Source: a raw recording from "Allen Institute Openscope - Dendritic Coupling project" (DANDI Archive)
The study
Awake, head-fixed mice, free to run on a wheel, watch Gabor sequences or natural movies, first regular and in later sessions with violated patterns. Two depths are imaged at once to ask whether coupling between apical dendrites and somata depends on how well visual input matches predictions.

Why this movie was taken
It is one of many recordings, an excerpt not chosen for its content. Female mouse 641331 (Rbp4-Cre;Camk2a-tTA;Ai93, 166 days), anteromedial visual area; GCaMP6f in layer 5 pyramidal neurons brightens as calcium rises with activity. Left: nominal 15 µm, aimed at apical dendrites. Right: nominal 360 µm, aimed at cell bodies. Contrast is fixed separately per panel; bright cells can ghost between panels. Clip 0 to 39.56 s, 135 frames, about 0.3 s apart (two raw frames averaged, then a 3-frame running mean, so fast events are blurred); smoothing is stronger on the right. Motion-corrected by the authors. Scale not recorded. Movies: 'flower' forward 0.7–9.7 s; 'Touch of Evil' reversed then forward 10.7–19.7 s; 'Touch of Evil' forward 20.7–29.7 s; 'flower' forward then reversed 30.7–39.6 s; 1 s blanks between. Mean running speed per 2 s bin was 19–75 cm/s.

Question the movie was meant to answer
Does activity in either plane change over time, where, and does any change relate to movie playback, running or the other plane?

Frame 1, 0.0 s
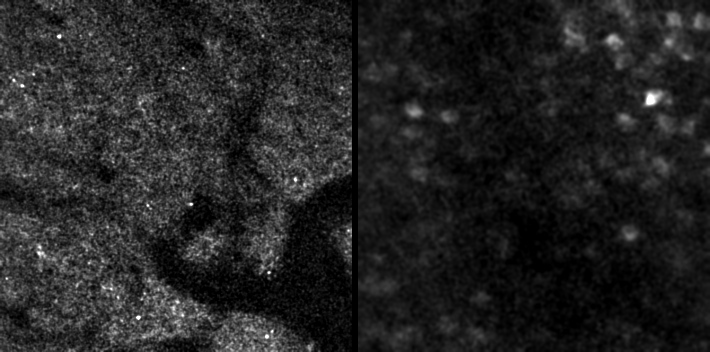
The system is a population of layer 5 pyramidal neurons in a higher visual area. Their cell bodies lie deep, and each sends an apical dendrite up to branch as a tuft near the pia. From other work, the somata integrate mainly basal and perisomatic input, while the tufts receive much of the long-range feedback. Back-propagating spikes and dendritic calcium spikes can link the two compartments, and the experiment asks whether that link depends on how well visual input matches prediction. GCaMP6f reports calcium in both planes, but no branch here can be traced to its soma.

At the start, before the first movie clip, the mouse is already running, so this is not a resting cortex. In the superficial plane, fine processes merge into a diffuse neuropil with scattered bright puncta, probably dendritic segments or spines cut in cross-section. The broad, unlabelled dark bands are probably pial vessels or their shadows. In the deep plane, most labelled somata are dim, and one is far brighter than its neighbours, with a moderately bright group around it. That fits sparse firing, with calcium high in few cells, but a single frame cannot separate recent spiking from strong expression or high resting calcium.

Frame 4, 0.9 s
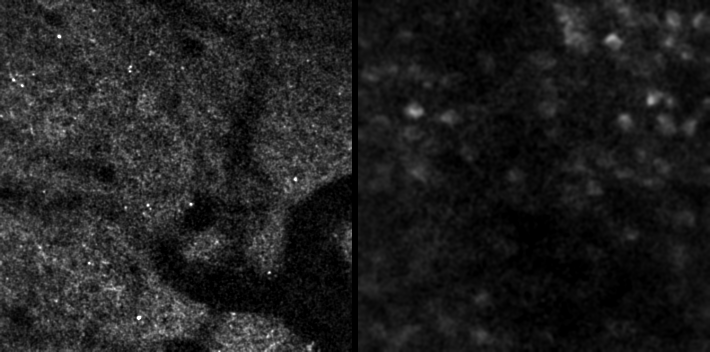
Activity is winding down in both planes after an event that ended around or before the start of the recording. The brightest deep neuron leads the decline: its soma dims steadily until it is only slightly brighter than its neighbours, which settles the earlier question, since most of that brightness was recent activity, not strong expression. Several other somata near the plane's margins and one isolated soma fade with it, while the steadily bright cells barely change, so this is mainly a set of neurons clearing calcium together. Presumably calcium pumps and exchangers are lowering calcium as GCaMP6f releases it; the temporal averaging blurs the true decay rate. The decline begins before the flower movie starts at about 0.7 s, so its onset cannot have triggered it.

The superficial plane dims too: its average signal falls by about a tenth, in step with a slightly larger fall in the deep plane, while single puncta add little. Tuft neuropil losing calcium alongside the somata is likely, but background light common to the two planes could contribute, and the tissue outline beside the large dark vessel shifts a little, so slight axial movement during running is also possible. Neither plane shows a movie response yet.

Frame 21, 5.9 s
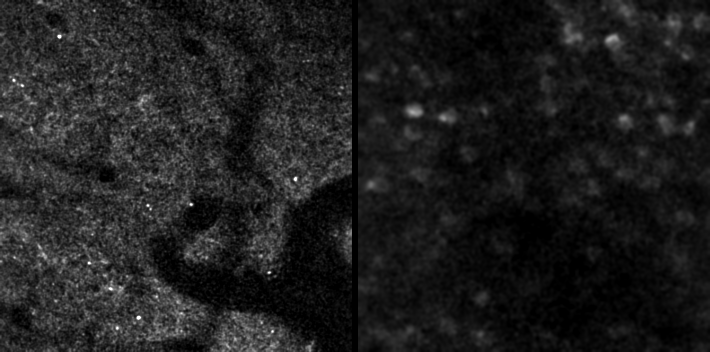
Individual neurons are firing in brief, separate bursts while the tuft layer has its own transient. In the superficial plane, about 1 s into the flower movie, several thin, branching processes brighten together on one side of the large vessel, peak at 2.1 s and have mostly faded by 2.7 s, as a different process lights up across the vessel. Whole stretches brightening together suggest calcium entry along dendritic branches, through dendritic spikes or back-propagating action potentials. A smaller vessel's contrast changes at the same time, so the tissue may have moved slightly, but that change persists after the branches have faded, so movement alone does not explain them.

In the deep plane, one soma near the margin begins to brighten by 1.2 s and peaks near 2.4 s, overlapping the dendritic event, with smaller rises in other cells around 2.1 s. A previously dim soma then flares from 3.2 s, peaks near 3.8 s and is back to baseline by 4.7 s, consistent with a short burst followed by calcium clearance. Steadily bright neighbours do not join in.

The strongest soma event thus follows the dendritic one by over a second, but the earlier soma runs alongside it. Shared input or a direct link could explain that overlap. The timing could suit a movie-onset response, but one presentation during running cannot establish it.

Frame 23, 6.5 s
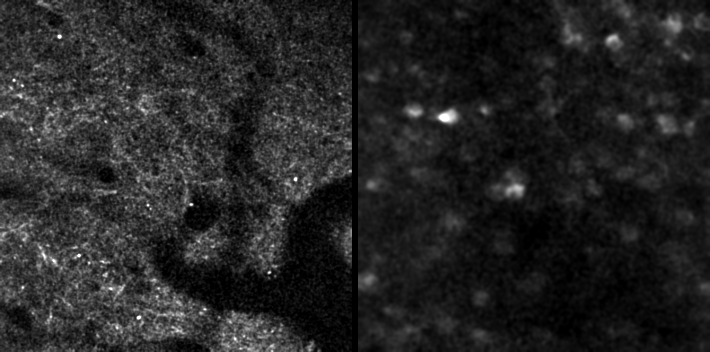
Tuft dendrites and several deep somata become active within the same 0.6 s, the closest match between the two planes so far. In the deep plane, a soma that was only moderately bright rises steeply by 6.2 s and further by 6.5 s, probably from a burst of spikes opening voltage-gated calcium channels. A compact cluster elsewhere rises from near background, and another soma appears at the plane's edge. The steadily bright neighbour beside the first soma does not join in and dims slightly, so firing remains selective.

In the superficial plane, thin processes and surrounding neuropil brighten, most strongly on the side of the large vessel where branches lit up earlier. The vessel outline hardly changes, so calcium entry explains this better than axial movement.

Shared input, arousal or back-propagating spikes could link the planes, but averaging hides which led. This happens over 5 s into the flower clip, so it is not an onset response, though image content or running could contribute.

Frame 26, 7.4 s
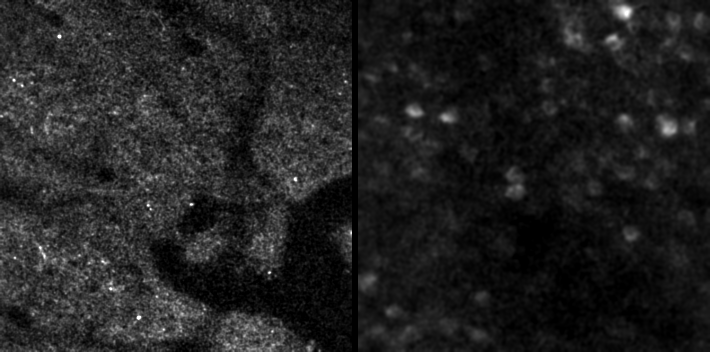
The shared rise is ending in the tufts, while activity in the deep layer passes to other neurons. The soma that flared stays bright until 6.8 s, then drops steeply by 7.4 s. The lower cell of the central cluster fades too, leaving two similar, dim somata. Both probably stopped firing and are clearing calcium, since the steady neighbour beside the first soma keeps its brightness.

Meanwhile, other deep neurons start to fire: an isolated soma brightens by 6.8–7.1 s and then eases, one farther to the side rises and stays high, and another flares sharply between 7.1 and 7.4 s. Their staggered timing suggests separate bursts rather than one population-wide drive.

In the superficial plane, most thin processes and neuropil fade after 6.8 s, though one short branch stays bright. A slight change around the small round vessel means axial movement may add to this dimming. The newly active somata have no matching broad tuft response, so the coincidence at 6.5 s does not hold for every deep burst. The flower clip is still running, so clip offset cannot explain these changes.

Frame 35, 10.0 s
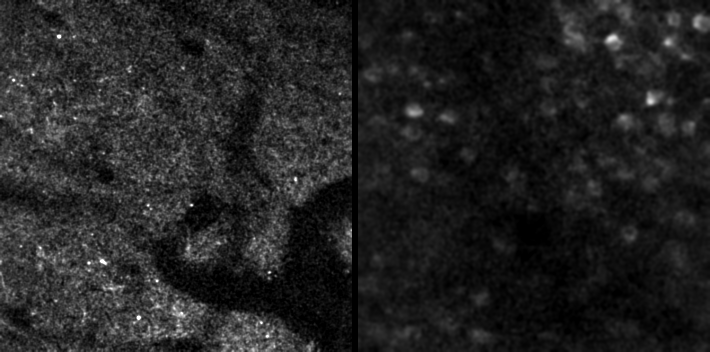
The deep layer passes through a quieter spell, and then neurons that were active at the very start fire again around the end of the flower clip. The brightest soma stays at its peak through 7.7–8.0 s and is close to background by 9.2 s, while the central pair and the bright cell near the plane's side fade sooner. These cells are probably clearing calcium after their bursts, because several steady neighbours stay visible.

The soma that dominated the opening frame, faint since about 1 s, begins to brighten by about 9.4 s and is much brighter at 10.0 s. At least two of the margin cells that were also bright at the start rise with it. Both episodes fall in a blank screen, the first before this clip and the second around its end at about 9.7 s. That suggests the same neurons respond when a clip stops, but the start before 9.7 s lies within the temporal averaging, and two episodes are few.

By 10.0 s, short processes and puncta also brighten in the superficial plane, mostly on the side of the large vessel that was active before. That is a second loose match between planes. Dendritic calcium entry is likely, although the small round vessel's changed outline leaves room for axial movement.

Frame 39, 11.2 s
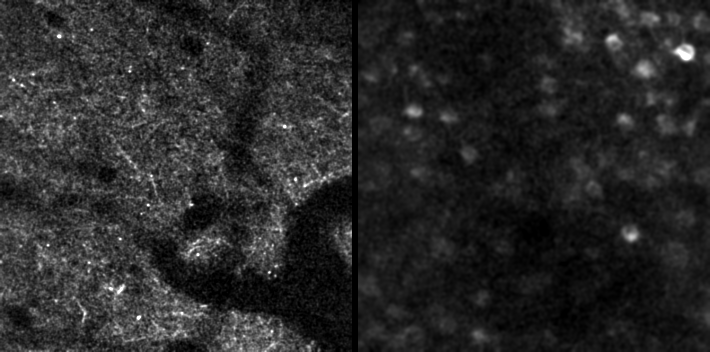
A new set of layer 5 neurons starts firing around the first "Touch of Evil" onset, and tuft dendrites brighten broadly soon after. Through most of the blank the soma that flared around the clip's end fades, probably clearing calcium. A soma nearer the plane's edge then appears by 10.6 s and is intensely bright by 11.2 s. Its bright rim around a darker centre fits calcium sensed in cytoplasm, with GCaMP6f largely excluded from the nucleus. A neighbour and an isolated soma deeper in the field follow by 10.9 s, while steady cells do not join in.

In the superficial plane, little changes until thin processes light up at 11.2 s, now on both sides of the large vessel. Branch-wide calcium entry is likely, but shifted vessel outlines mean movement may have brought some processes into focus.

The clip starts near 10.7 s, so an onset response is plausible. Averaging could make the 10.6 s rise look early, and it also leaves the soma-before-tuft order uncertain.

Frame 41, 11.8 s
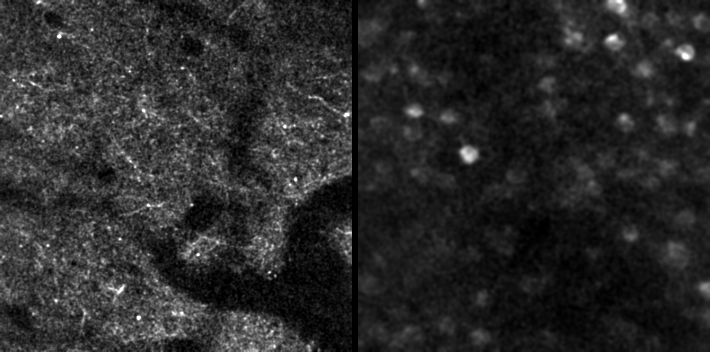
Within about a second of the "Touch of Evil" onset, both planes reach their strongest joint activity so far. In the superficial plane, thin processes on both sides of the large vessel light up along their length and the neuropil brightens, peaking at 11.5 s. By 11.8 s some branches have begun to fade while others, including a forked process beyond the vessel, are still at their brightest. The branches differ in timing and the large vessel's outline is nearly stable, so calcium entry into many dendrites explains this better than a focus shift.

The deep plane's average signal peaks at the same moment, but its active cells are already changing. A previously faint soma brightens steeply by 11.5 s and further by 11.8 s, probably from a burst of spikes, and two more cells at the plane's margins follow. The isolated soma and the intensely bright cell hold until 11.5 s and then fade, fitting calcium clearance after their bursts, while several steady cells barely change.

So broad tuft activation accompanies a relay of somatic bursts, not one sustained volley. Shared visual or running-related drive could produce both, and background light common to the planes may add to the match in their averages, so this does not show direct coupling.

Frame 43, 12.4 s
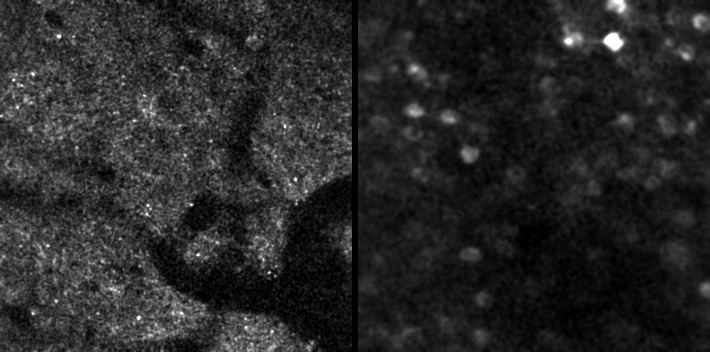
The broad tuft activation is ending while deep-layer firing concentrates in a new small group. One already bright soma climbs through 12.1 s to the display limit by 12.4 s, probably from repeated spikes adding calcium faster than it is cleared. Its neighbour jumps mainly in the last step, a cell at the plane's margin rises, and a faint soma elsewhere becomes clear. The brightest central soma holds until 12.1 s and then falls, and several cells active at the clip's onset fade throughout, consistent with staggered bursts rather than one shared drive.

In the superficial plane, most thin branches dim by 12.1 s and are nearly gone by 12.4 s, though the neuropil is still brighter than before the clip. The deep plane's average falls alongside it, so the planes do not move in opposite directions as wholes; a few strongly firing somata rise against a shared decline. Calcium clearance is likely, but small vessel outlines also change, so axial movement may contribute. The faint rounded shape appearing in the superficial plane matches the flaring soma's position and is probably its ghost, not tuft activity. The clip continues, so its end cannot explain the tuft decline.

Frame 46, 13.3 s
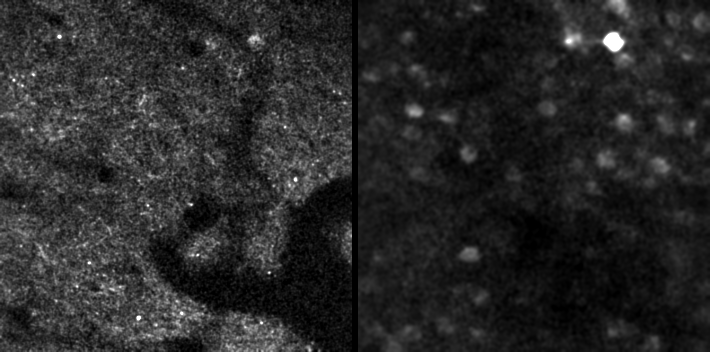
One layer 5 neuron keeps firing hard while others around it take turns. The soma that reached the display limit stays there. Its saturated area widens slightly and its ghost in the superficial plane strengthens, so calcium is probably still climbing beyond the visible range, as expected if spikes keep arriving faster than calcium is cleared. Between 12.7 and 13.0 s, at least four faint or unseen somata appear together, including one beside it and two deeper in the field, and they hold to 13.3 s. Meanwhile several earlier active cells fade, though a few steady somata barely change.

The shared step fits common input to a subset of cells, about 2 s into the clip and so not an onset response. However, small vessel outlines in the superficial plane also change, so an axial shift could have swapped some cells in and out of focus.

Tufts stay mostly quiet, with only a few thin processes becoming clearer by 13.3 s. Strong somatic firing here thus brings no broad tuft activation, though that cell's own tuft may lie outside the imaged plane.

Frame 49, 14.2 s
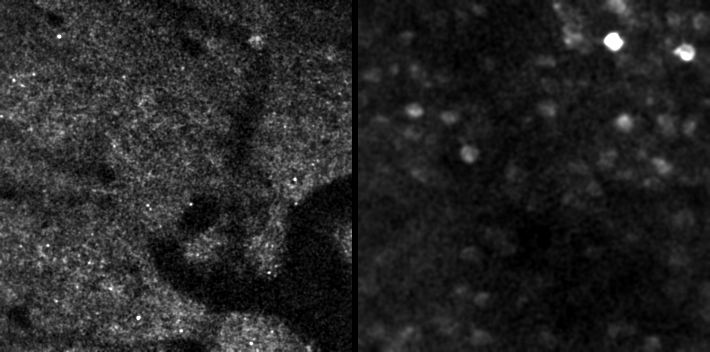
The margin neuron that fired just after the "Touch of Evil" onset fires again, while the dominant cell stays highly active. The margin cell had faded to a faint ring by 13.3 s. It brightens slightly at its lower rim by 13.6 s, rises steeply by 13.9 s and climbs further by 14.2 s. Because the same ring was already visible, a burst of spikes explains the rise better than a cell moving into focus. A second burst within about 3 s means this neuron is driven more than once by the same clip. A short spur beside it may be the base of a dendrite.

The dominant soma remains at the display limit, but its ghost in the superficial plane, which is not clipped, peaks around 13.6 s and is weaker by 14.2 s, so its calcium has probably begun to fall. Elsewhere an isolated soma drops abruptly by 13.6 s and others by 13.9 s, fitting calcium clearance, while some steady cells persist. The isolated cell's step is sharp enough that averaging of a very brief event, or a small focus shift, could have shaped it.

Tufts show no broad response: a few thin processes fade, and slightly changed vessel outlines leave axial movement possible. The clip is still running.

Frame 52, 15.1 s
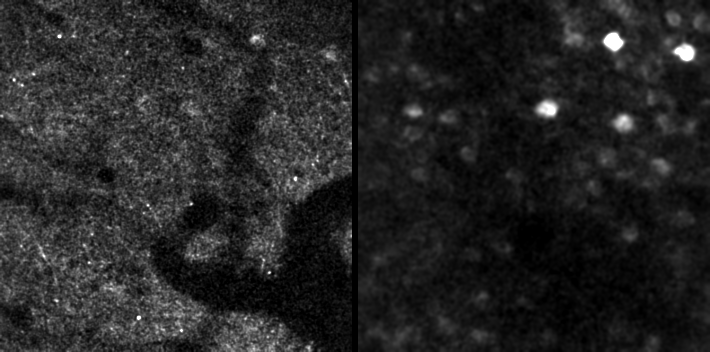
A third neuron joins the two highly active layer 5 cells, while activity falls elsewhere. A faint central soma brightens by 14.5 s, rises steeply by 14.8 s and peaks at 15.1 s, probably because a burst of spikes is loading it with calcium. The margin cell keeps climbing until its dim centre is nearly lost at the display limit; out-of-focus cytoplasmic light and saturation can explain this without GCaMP6f entering the nucleus. A nearby, usually steady soma roughly doubles to a sharp peak at 14.8 s and then eases, and a more distant one is lower by 15.1 s, fitting calcium clearance.

The dominant cell still looks saturated, but its ghost in the superficial plane keeps weakening, to a little over half its 13.6 s peak. Its calcium is probably falling behind the display limit, even as the margin cell's ghost grows.

In the superficial plane, a thin branching process lights up along its length by 14.5–14.8 s and stays visible. Local dendritic calcium entry is likely, though small vessel outlines change, so axial movement may contribute. New rounded spots match the active somata and are probably ghosts. With no broad tuft response, strong firing in a few cells still lacks a plane-wide dendritic counterpart mid-clip.

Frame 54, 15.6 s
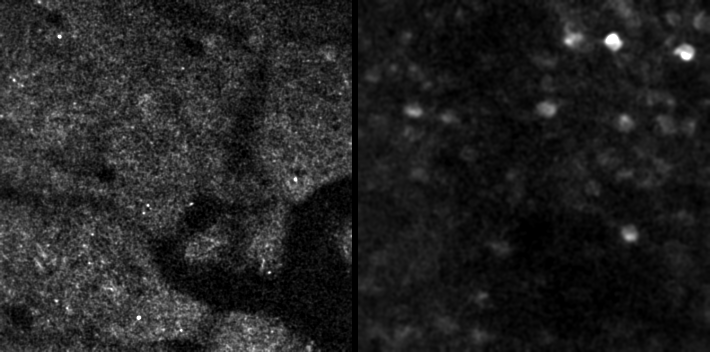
The group of layer 5 neurons that dominated the last second is losing calcium together while two others begin to fire. The central soma that joined last falls to a moderate level by 15.6 s, a nearby soma fades with it, and the margin cell drops enough for its dim centre to reappear beside a still bright lower rim. Falling calcium after their bursts fits this best. The dominant cell stays near the display limit, but its saturated area shrinks and its ghost is down to about two fifths of its 13.6 s peak, so its slow decline continues. Meanwhile the isolated soma that fired after the clip's onset brightens steeply again, and the dominant cell's neighbour rises steadily, so this is not a general dimming.

In the superficial plane, the branching process loses its continuous outline, leaving short segments. Softened small-vessel outlines make a focus shift a real alternative to calcium clearance.

If the clip's reversed and forward halves are equal, playback changed direction near 15.2 s. Temporal averaging and the constant turnover of active cells prevent attributing the switch to it.

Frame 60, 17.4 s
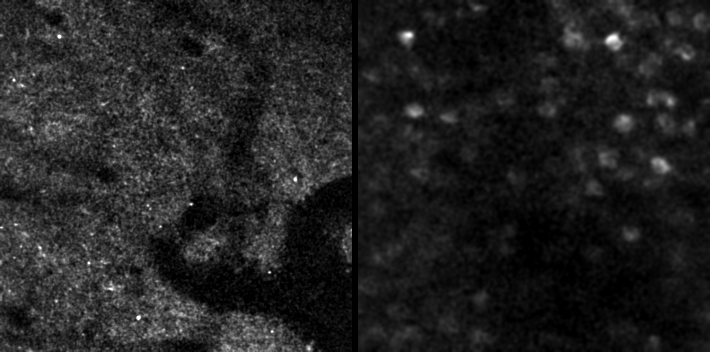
The earlier active group keeps clearing calcium while layer 5 firing passes on in two steps, partly to neurons that have already fired in this clip. The margin cell fades to a faint ring by about 16.5 s, and the isolated soma, still bright at 15.9 s, drops just as steeply, so its burst was brief. The dominant cell eases below saturation, supporting falling calcium, yet stays bright; its neighbour peaks around 15.9–16.5 s and then fades.

A compact source flares at 16.2 s, peaks through 16.8 s and is nearly spent by 17.4 s. Being smaller than nearby somata, it could be a thick dendrite or part of a cell body. At 17.1 s two somata that stepped up together near 13.0 s brighten again and strengthen by 17.4 s. Their joint return points to input they share, perhaps tied to particular images. A distant isolated soma climbs gradually before jumping at 17.4 s.

In the tuft layer, short processes and puncta brighten modestly beside the large vessel around 16.2–16.5 s, then mostly fade. This overlaps the compact flare but not the later somatic rises. Blurred small-vessel outlines leave axial movement possible. The clip continues, so neither step marks its onset or end.

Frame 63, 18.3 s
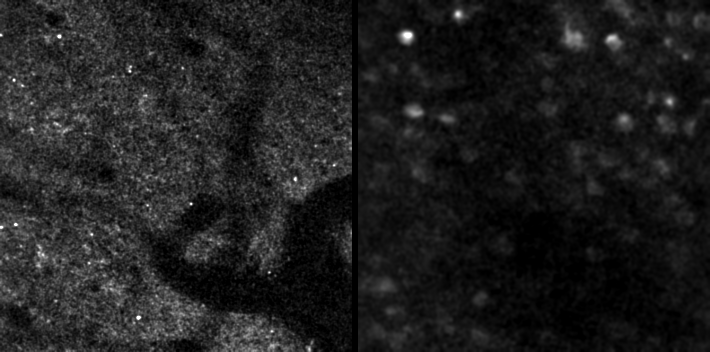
The two lower layer 5 somata that had just become active are already clearing calcium, so their bursts were brief. Both hold until about 17.7 s, dim by 18.0 s and are nearly lost by 18.3 s. The formerly dominant cell keeps easing, and a steadier soma above the pair weakens last. The distant isolated soma instead brightens further by 18.0 s, probably from continued spiking. Near the same edge, a small source is faint at 17.7 s and bright from 18.0 s; it could be a thick dendrite or part of a soma.

Not all of this need be firing. From 18.0 s, one ring-like cell shrinks to a spot, another spot sharpens as the patch beside it fades, and a central soma gains a spur. These changes of shape, together with altered small-vessel outlines in the superficial plane, suggest a slight focus shift.

Tufts add only a few puncta and short processes, with no broad response to accompany the somatic turnover mid-clip.

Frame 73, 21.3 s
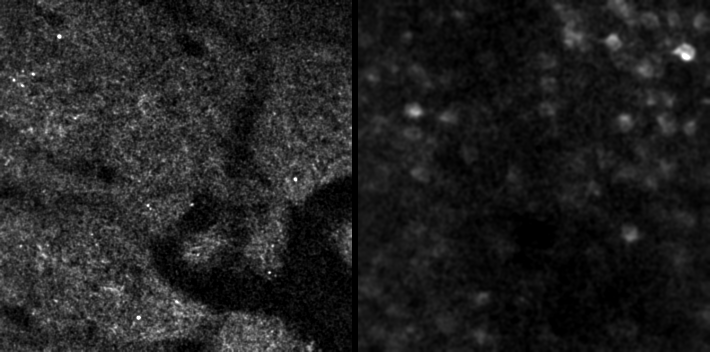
Layer 5 activity first declines mid-clip, then a few neurons fire around the blank, and the next clip's onset brings back cells that fired after the previous onset. The distant isolated soma fades gradually from 18.9 s and is nearly lost by 20.4 s, fitting calcium clearance, while the small source near it vanishes by 18.9 s.

A source at the plane's edge flares briefly at 19.5–20.1 s, and a persistently visible soma brightens by 19.8 s, peaks near 20.4 s and then eases. The soma that was brightest at the start and rose at the last clip's end brightens again, more weakly, at 19.8 s. The clip ends near 19.7 s, so an offset response is possible, though temporal averaging leaves it uncertain. Between 20.7 and 21.3 s the margin soma jumps to the display limit again. A neighbour, a cell near the same margin and the isolated soma that accompanied it at the first "Touch of Evil" onset rise too. The same small group firing within about a second of both onsets strengthens the case for a stimulus-locked response.

Tufts show only short processes brightening around 18.9–19.8 s and a few segments by 21.3 s. Unlike the first "Touch of Evil" onset, this one has not yet brought broad dendritic activity, so the tufts do not follow the somatic repeat.

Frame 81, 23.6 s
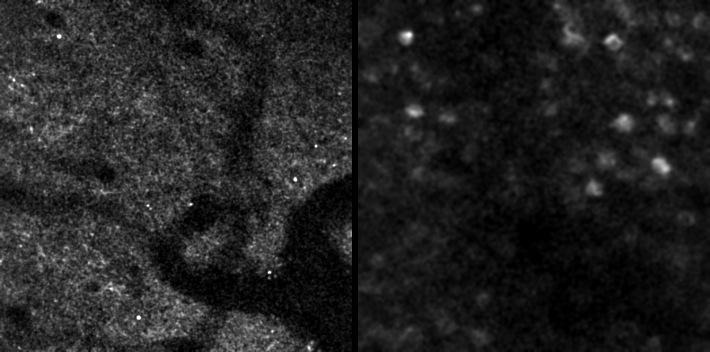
Layer 5 neurons fire in an order already seen in the previous clip. The onset-timed margin cell and the isolated soma peak first, at about 21.6–21.8 s; the margin cell is dim by about 22.4 s, fitting a short burst and calcium clearance. The compact source, which could be a thick dendrite or part of a soma, flares by 22.1 s and fades from 22.7 s. By 23.3 s at least three somata brighten together as a steadier one strengthens, and a distant isolated cell follows. Most of these took the same turns between about 15.5 and 18.0 s, about 5.9 s earlier. That was in the later part of the reversed-then-forward clip, so the likeliest reason is that the same forward images drove them twice; in mouse V1, brief episodes of firing recur at fixed times in a repeated movie [PMC8397750].

In the superficial plane, two well-separated thin processes on either side of a vessel branch light up along their length at 21.6 s, peak together and are gone by about 22.4 s. Calcium entry along dendrites is likely, though vessel outlines shift. This tuft response is far smaller than the one after the first "Touch of Evil" onset. The later somatic group coincides with only a few faint processes and puncta.

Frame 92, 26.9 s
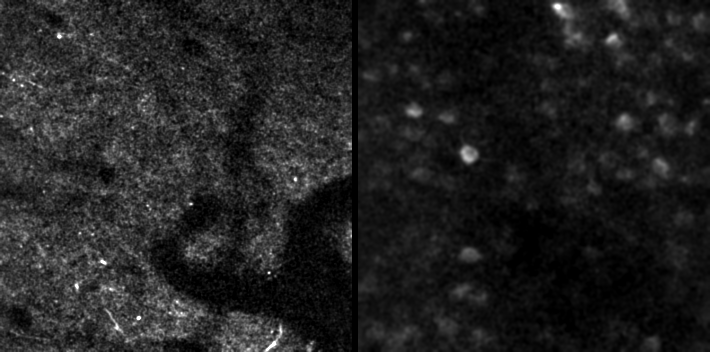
The last layer 5 group falls quiet, and about 6 s into the clip somata and several tuft branches become active again, close together in time. The brightest soma of that group drops steeply by 24.2 s and its two neighbours follow, while the distant isolated cell fades over more than a second. Staggered calcium clearance fits, since steady cells persist. The compact source flares again at 25.4–25.7 s and is gone by 26.3 s.

At 26.3 s that same brightest soma fires again, so cells can return within about 3 s. A lower soma joins it, and by 26.9 s a ring-like soma and a source at the plane's edge have appeared. The ring-like and lower somata were also active within about a second of each other early in the previous clip.

In the tufts, isolated thin processes light up briefly at 24.2 and 24.8 s. Short segments brighten by 26.3 s, and at 26.9 s several elongated branches are bright. Among them is the pair that lit up at 21.6 s, again rising and peaking together on either side of a vessel branch. They are too thin to be soma ghosts, so calcium entry along dendrites is likely, despite slight vessel changes. Repeated joint activation suggests branches of one neuron or a shared input. Shared input or back-propagating spikes could link the planes.

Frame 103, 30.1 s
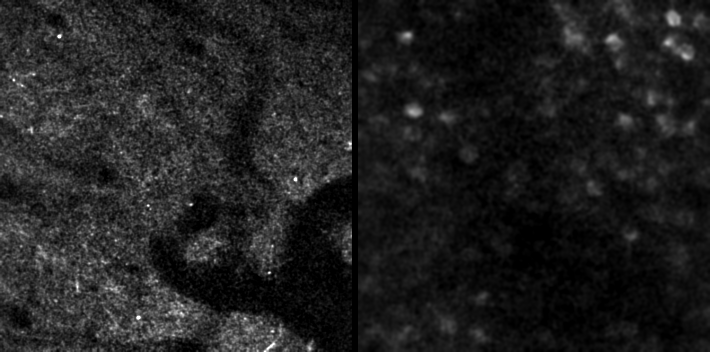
A small group of layer 5 neurons fires through the late part of the clip, falls quiet just before it ends, and gives way to other cells around the blank. The ring-like soma reaches the display limit by 27.2–27.5 s, dips at 27.8 s and peaks again near 28.6 s, and the source at the plane's edge dips and recovers with it, probably from two bursts of spikes. The lower soma also brightens again by 28.0 s, and one below it builds up to 28.6 s. All drop steeply by 29.5 s, fitting shared loss of drive and calcium clearance, although averaging blurs how close this was to the end near 29.7 s. By 30.1 s a cluster of somata near the plane's margin is bright, including cells active in earlier blanks. An offset response is possible, but one of them had already flared at 28.6 s, and the distant isolated cell began to brighten by 29.5 s.

The tufts' elongated branches mostly fade by 27.8 s. Thin processes and puncta then brighten on both sides of the large vessel at 28.0–28.3 s, alongside the somata's second rise. The recurring pair of branches brightens again from 28.3 s and stays bright into the blank, beyond the somatic decline. Shared input or back-propagating spikes could explain the overlap; changed small-vessel outlines leave axial movement possible.

